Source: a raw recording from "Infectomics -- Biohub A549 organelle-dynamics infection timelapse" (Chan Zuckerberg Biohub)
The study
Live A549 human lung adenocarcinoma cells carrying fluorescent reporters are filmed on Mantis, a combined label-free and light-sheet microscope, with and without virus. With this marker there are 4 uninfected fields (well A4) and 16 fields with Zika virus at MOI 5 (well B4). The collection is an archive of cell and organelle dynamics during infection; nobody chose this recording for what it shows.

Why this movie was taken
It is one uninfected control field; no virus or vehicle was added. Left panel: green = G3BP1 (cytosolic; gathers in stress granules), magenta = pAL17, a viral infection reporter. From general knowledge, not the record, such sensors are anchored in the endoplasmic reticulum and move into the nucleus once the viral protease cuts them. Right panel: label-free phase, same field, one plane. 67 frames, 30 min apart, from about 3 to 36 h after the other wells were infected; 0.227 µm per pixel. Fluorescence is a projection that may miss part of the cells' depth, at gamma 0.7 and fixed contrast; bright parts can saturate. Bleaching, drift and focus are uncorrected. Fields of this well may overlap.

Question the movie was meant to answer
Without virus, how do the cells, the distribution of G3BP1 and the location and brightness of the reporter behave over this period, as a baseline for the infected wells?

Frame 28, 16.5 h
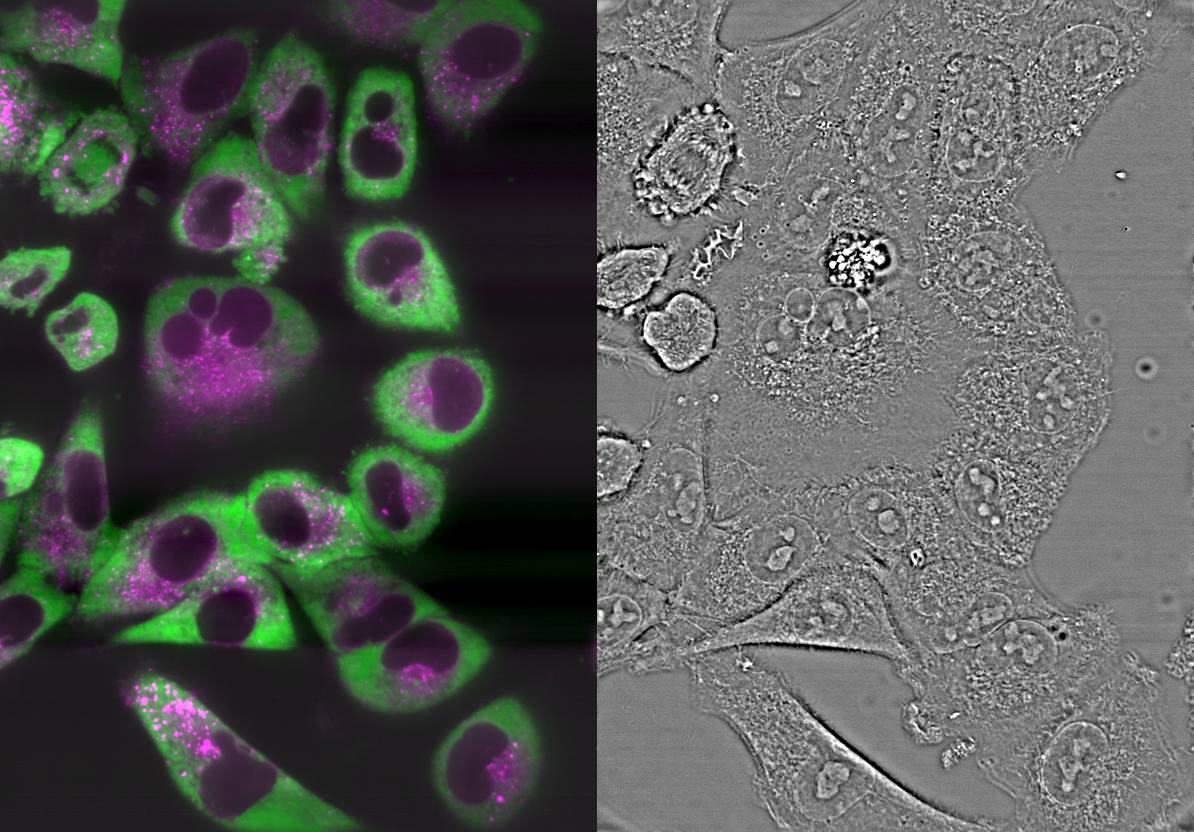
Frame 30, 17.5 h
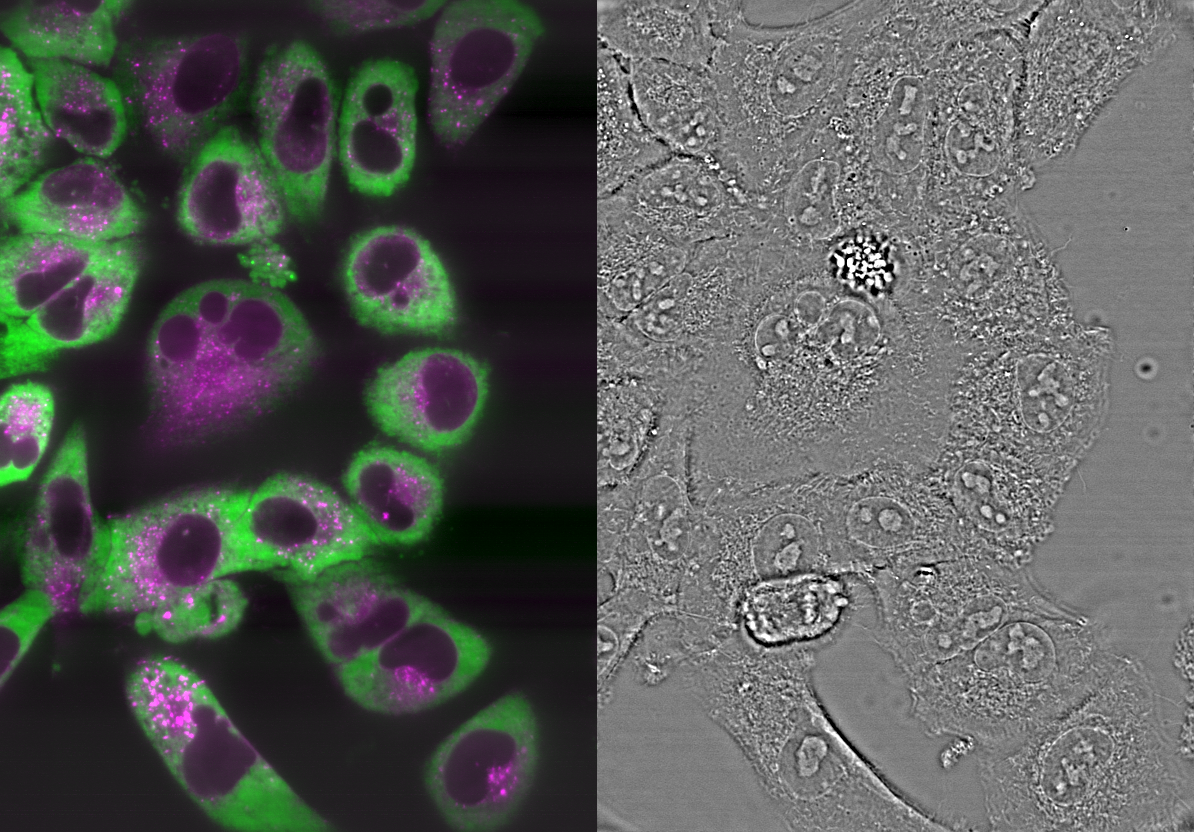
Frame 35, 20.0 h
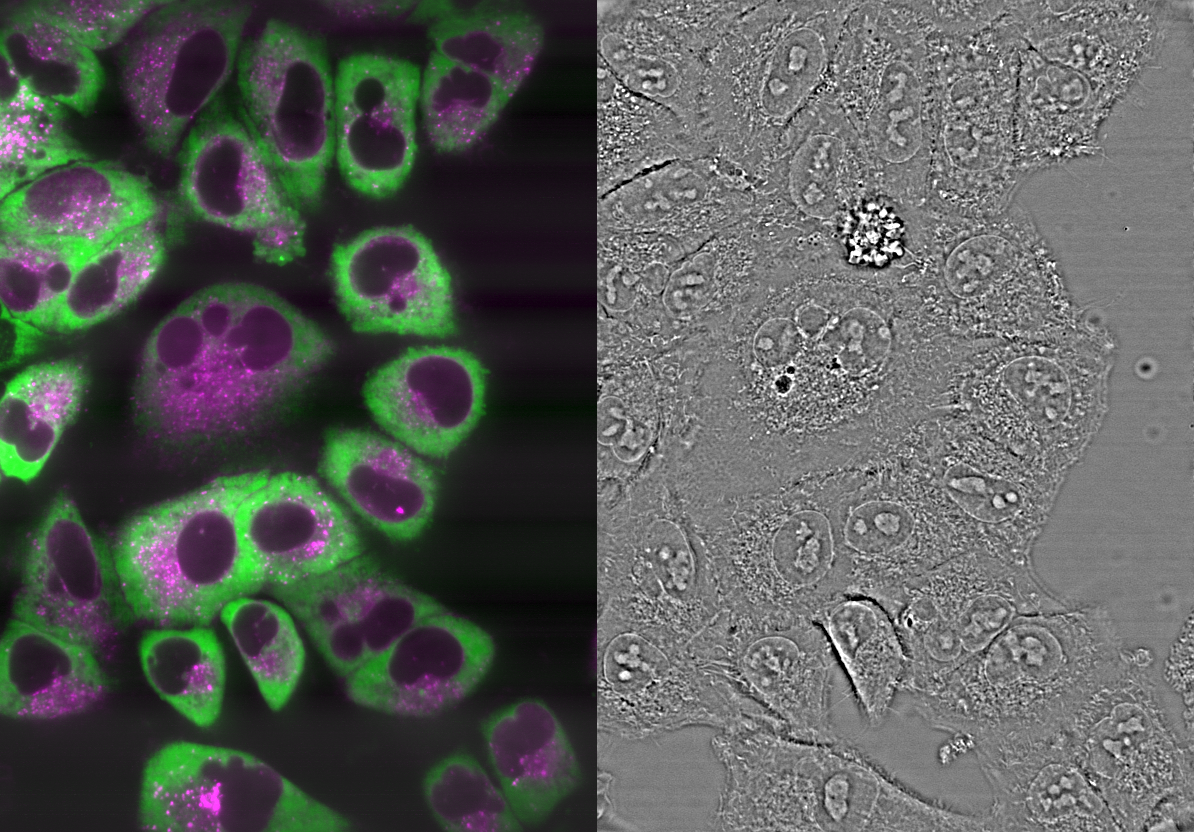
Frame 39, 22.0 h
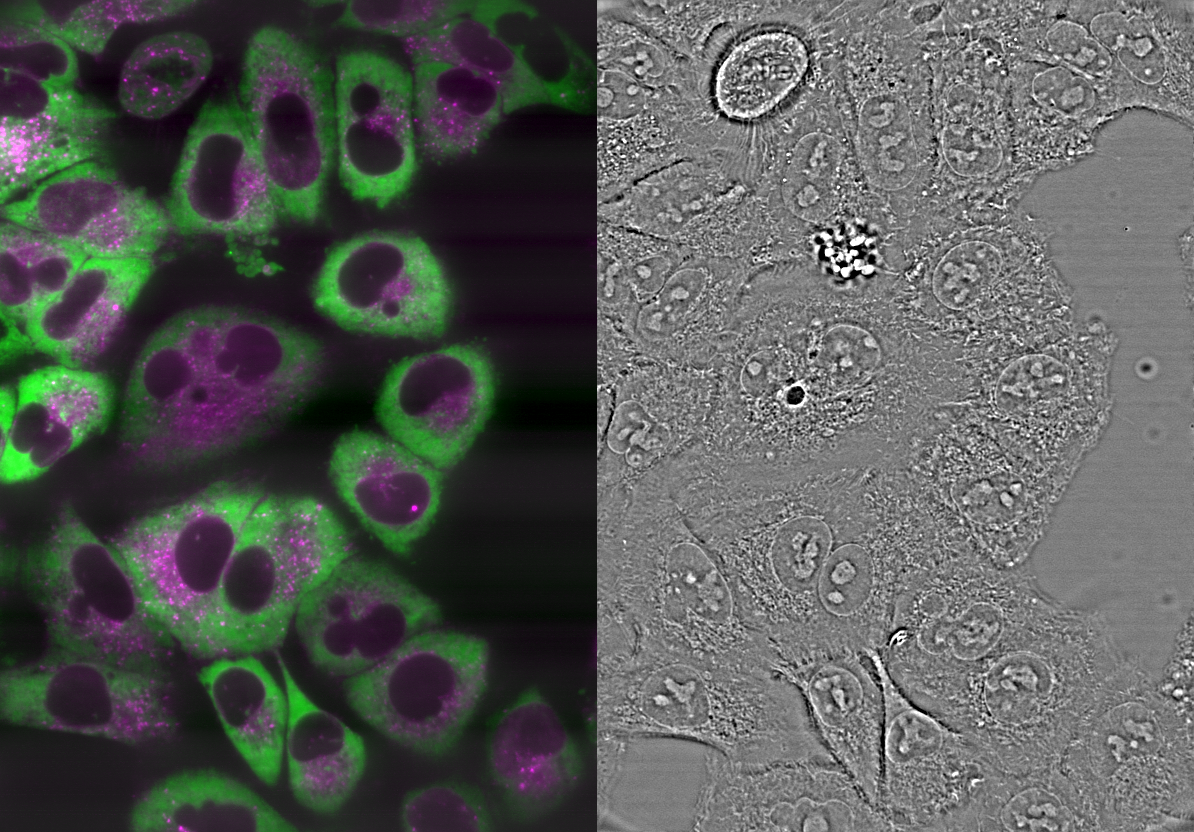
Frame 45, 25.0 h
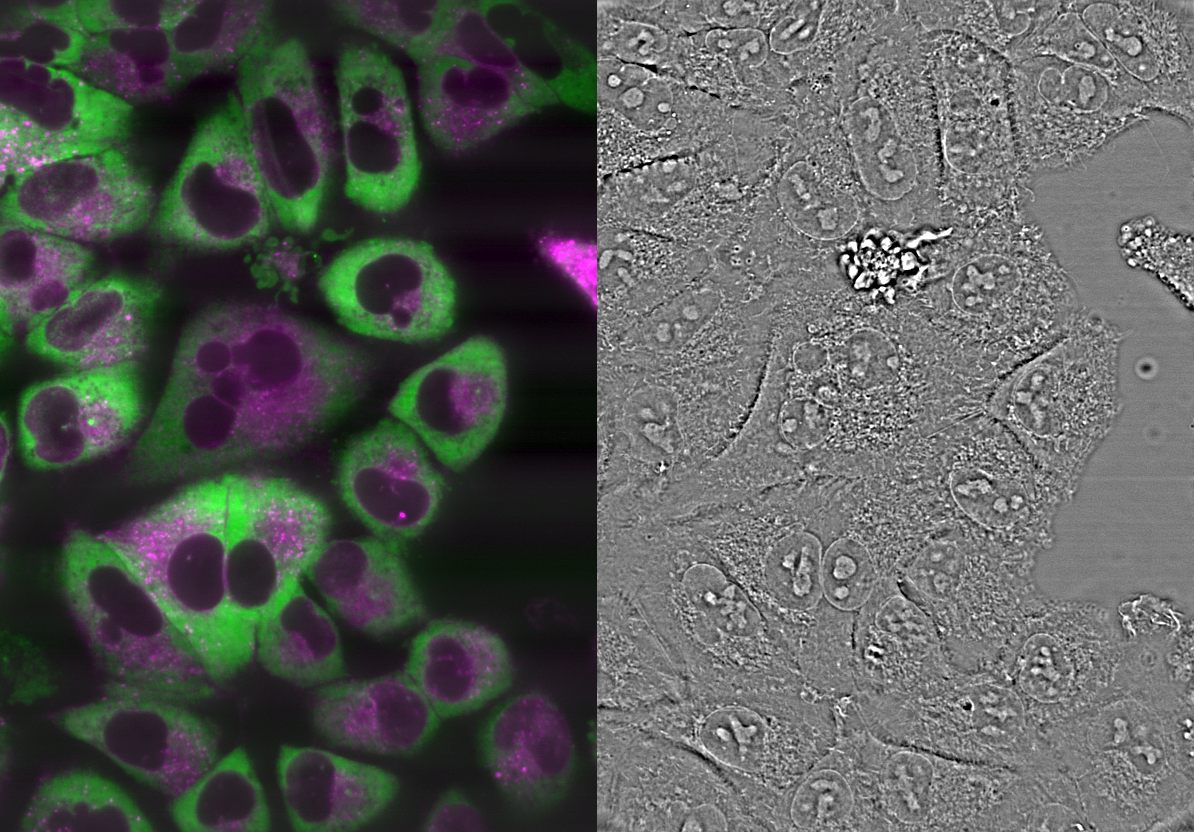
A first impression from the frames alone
One compact reporter spot keeps its place in the nuclear area for about 15 h, then dims just before mitosis. A single bright reporter spot lies within the nuclear outline from about 16.5 h to 31 h. It stays near the same nuclear edge while the cell moves and the general reporter signal falls. It dims by 32.0 h, the nuclear boundary is gone at 32.5 h, and the spot is not obvious in either daughter. The nucleoplasm does not brighten, so this is unlike diffuse release by cleavage. A pocket of endomembrane in the nuclear envelope, an intranuclear reporter aggregate, or a vesicle pressed on the nucleus could each explain it (inference). Loss at mitosis favours a structure tied to the envelope.

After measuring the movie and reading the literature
A lasting reporter spot in an uninfected nucleus
In one uninfected lung cancer cell, a compact spot of virus sensor stayed within the outline of the nucleus for about 20 hours, became several times brighter and was fainter in the two frames before the nucleus broke down, but what it is and where it went are unknown.

The decisive test is missing. Only projections are available, so nothing shows whether this spot is inside the nucleus in depth or made of membrane. What follows rests on one cell followed to division (1 of 1) and a second cell with a similar spot that did not divide.

The cell was born at about 5.0-5.5 h. A faint reporter spot is measurable at 11.5 h and in 41 of 42 frames until 32.0 h, starting about five hours before the reader's range. I seeded those measurements by eye and kept to green-poor pixels, so nuclear placement is partly built in; two unseeded searches also tracked the spot over parts of this time. In 13 sampled frames it lies beside one nucleolus by eye. A fixed anchor is not proven: the distance varies from 0 to 1.6 um and is ordinary for a point in this nucleus.

The spot brightens from 4.8 to at least 37.8. Most of the rise comes while the surrounding nuclear and cytoplasmic signals also rise, so a depth shift may contribute. Frames with similar nuclear-area signal, 18 and 36, still differ sixfold, and the later, smaller rise runs against falling surroundings; real brightening is likely, its size uncertain. The nuclear area itself brightened about twofold in frames 24-35, contrary to the first reader.

G3BP1 shows no excess at the spot. This weakly favours packed membrane or an aggregate over a cytosol-filled channel; reporter strands, the positive control, showed green by eye in only 3 of 8 frames.

The spot falls to 17.8 and 11.2 in the two frames before nuclear breakdown. Dips at 15.5 and 19.0 h recovered, so the projection could have produced this fall. At 32.5 h one of many clumps matches its last brightness, about 10 um away. Dissolution, intact release and loss from view all remain open; the argument that loss at mitosis favours an envelope structure fails.

Among five other movies, one uninfected field has a second persistent spot, for about 11 h, brightening by eye. The growth-to-mitosis course repeats in none. Fainter dots and strands appear in both wells. In one infected field viewed, many nuclei fill diffusely instead.

The nearest work I opened reviews nucleoplasmic reticulum (PMC9243388): envelope invaginations, sometimes near nucleoli, forming in interphase. I guess, at 0.45, an envelope-linked sensor body of that family, probably promoted by the sensor. What remains new is one time course. The record has no paper. Practical note: a single nuclear spot like these two occurs without virus.

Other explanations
1. Sensor aggregate within the nucleus, without membrane: about 0.25. For: round, no green excess, long-lived, brightens; the nuclear area also brightened about twofold in frames 24-35. Against: no lasting nuclear filling; cytoplasm brightened too. Not separable here.

2. Cytoplasmic vesicle or lysosome above or below the nucleus, perhaps in a dent: about 0.2. For: bright vesicles are abundant; the projection lacks depth; the spot dips and recovers; distances to nucleolus and edge vary. Against: about 20 h within the outline, no G3BP1 excess, nucleolar neighbour unchanged by eye.

3. Cytosol-filled fold or channel seen end-on: about 0.08. For: strands exist and some show green. Against: no green excess at the spot, but the control is weak.

4. Artefact of camera, splice or display alone: about 0.02. The spot moves with the cell and is seen in 41 of 42 frames. Depth change could still create or exaggerate the brightening and the final dimming; saturation hides the true size of the late rise.

5. Fate: intact release into the cytoplasm at nuclear breakdown is not excluded (frame-60 clump); nor is dissolution or loss from the projection.

6. Viral cleavage: well is uninfected. In one infected field viewed, many nuclei fill diffusely, unlike this spot.

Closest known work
NEAREST OPENED: PMC9243388 (passages), review of nucleoplasmic reticulum. Same: envelope invaginations inside nuclei, also in tumour lines, partly associated with nucleoli, able to form in interphase; some expressed inner-membrane proteins induce intranuclear membrane. Differs: no round sensor spot followed through a cell cycle in the passages read. Left as new: only a time course of one spot in one cell, with identity unproven.

PMC5547041 (passages): new tubules form in interphase with local delivery of lipids and lamins. Differs: tubules, induced by drug, other labels.

PMC12336820 (passages): ER-anchored flavivirus protease reporter that moves to the nucleus after cleavage. No uninfected nuclear spot in the passages read.

PMC10559310 (passages): a persistent focus, mostly one per cell, wrapped in ER membrane. Differs: cytoplasmic, transfected plasmid DNA.

Abstracts only: PMC6929123 and PMC5584251 (nucleoplasmic reticulum; an ER protein with apparent nuclear signal); PMC8430881, PMC2737311, PMC3618057 (ER stacks or puncta induced by expressed proteins); PMC9640912 (flavivirus ER reporter).

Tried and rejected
Detectors: loose nuclear masks found mostly cytoplasmic vesicles, though they tracked the main spot. Stricter masks lost the main spot, so their negative was not used. An annulus detector returned nothing; rerun, it ranked the main spot first in the main movie but was swamped by vesicles. The tightest version did not list the main spot; its candidates were only judged by eye. No frequency is claimed.

Following the spot through mitosis failed. Special closeness to nucleoli was dropped (ordinary ranks). The claim that bleaching or brightness cannot explain the rise was narrowed: surroundings also rose during frames 24-35. The claim that the nucleoplasm did not brighten was dropped. A dimmer, less stable spot in a neighbouring cell, frames about 28-46, is not counted as a repeat.

Not done, no calls left: nuclear rotation, panel registration, a measured curve for the second cell, other dividing cells as controls.

